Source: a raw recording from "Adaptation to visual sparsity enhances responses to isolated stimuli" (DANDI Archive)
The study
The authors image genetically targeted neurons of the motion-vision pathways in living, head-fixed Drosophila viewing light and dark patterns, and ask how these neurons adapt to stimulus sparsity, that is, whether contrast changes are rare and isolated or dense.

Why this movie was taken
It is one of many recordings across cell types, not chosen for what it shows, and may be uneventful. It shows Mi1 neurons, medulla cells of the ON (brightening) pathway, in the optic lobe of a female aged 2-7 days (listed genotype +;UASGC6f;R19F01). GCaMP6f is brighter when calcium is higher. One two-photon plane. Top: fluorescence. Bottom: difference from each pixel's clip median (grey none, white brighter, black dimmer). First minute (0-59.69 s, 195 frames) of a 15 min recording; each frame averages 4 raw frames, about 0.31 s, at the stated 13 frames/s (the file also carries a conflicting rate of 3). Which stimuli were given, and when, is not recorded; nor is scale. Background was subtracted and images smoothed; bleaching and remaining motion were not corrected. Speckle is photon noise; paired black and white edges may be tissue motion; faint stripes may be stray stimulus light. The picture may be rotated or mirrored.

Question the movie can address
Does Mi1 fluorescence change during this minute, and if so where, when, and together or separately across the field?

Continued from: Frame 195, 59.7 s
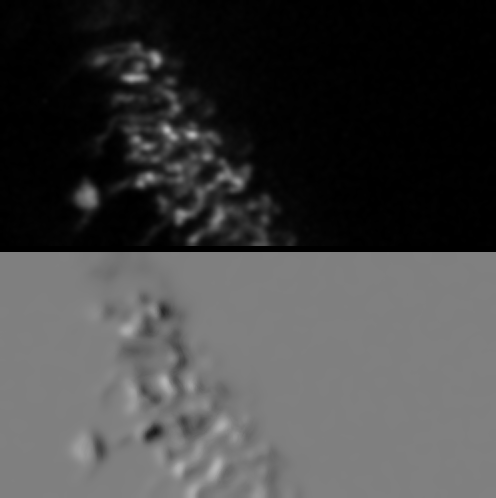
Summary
Mi1 cells carry brightening signals, one cell per medulla column. From other work, light hyperpolarises L1, relieving glutamate-gated inhibition, with GABA also involved [PMC6845231], so that Mi1 depolarises, calcium enters and acetylcholine is released onto T4 cells. GCaMP6f showed two kinds of calcium change. The whole array brightened together, often within one frame, at 7.1, 13.2, 19.4, 25.2-25.5, 31.1, 37.2, 43.4, 49.2-49.5 and 55.1 s, about every 6.0 s. Between these rises, column groups changed separately: the array fell to a broad low by 20.9 s, the middle recovered first (24.6 s), lows reached the middle and then the cut-off end (33.2-35.4 s), and neighbouring groups held opposite states (52.9-54.8 s). The column pattern partly repeated every 24 s. One soma rose strongly at 7.1, 31.1 and 55.1 s, moderately at 13.2 and 37.2 s, and hardly at the other shared rises.

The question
Mi1 fluorescence clearly changes, repeatedly and along the whole arbor band, both together and separately. Together: shared rises recur at intervals of 5.8-6.2 s, and a second Mi1 fly in the dataset rises within about 1.2 s of each, so a common stimulus, probably field-wide brightening, is the likeliest cause. The rises at 19.4, 43.4 and 49.5 s are the cleanest, because the soma barely changes. Separately: at 24.6 s the middle is high while both ends are low, and from 52.9 to 54.8 s adjacent groups differ. Sideways displacement also tends to repeat every 24 s, so focus may add to some rises and limits the fine pattern at 0.0, 36.9 and 59.7 s. The movie answers the question at the level of column groups, and only partly for single columns. It cannot identify the stimulus or show adaptation.

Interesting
1. The soma answers only some of the shared rises, on a 24 s cycle, and fades over roughly 0.5-3 s. Its own process follows it, whereas the nearby fibre follows its arbor and not the soma, so they are probably different cells. The cycle could reflect a column that sees only some stimulus phases, or a different labelled cell type. Moderately sure of the pattern, not of the cause. Label single cells and image soma and arbor in volume with a calcium-insensitive fluorophore.

2. Adjacent groups kept a sharp border for about 2 s. This could reflect a contrast edge, sharpened by surround inhibition. The border is fairly certain, its cause is not. Present edges at known positions, then block GABA or glutamate receptors.

3. The tissue's movement seems locked to the same cycle as the responses. Flies have muscles that move the retina with visual motion [PMC10103069], which would also shift each column's view. Low confidence. Film the retina and legs, and compare responses with those muscles silenced.

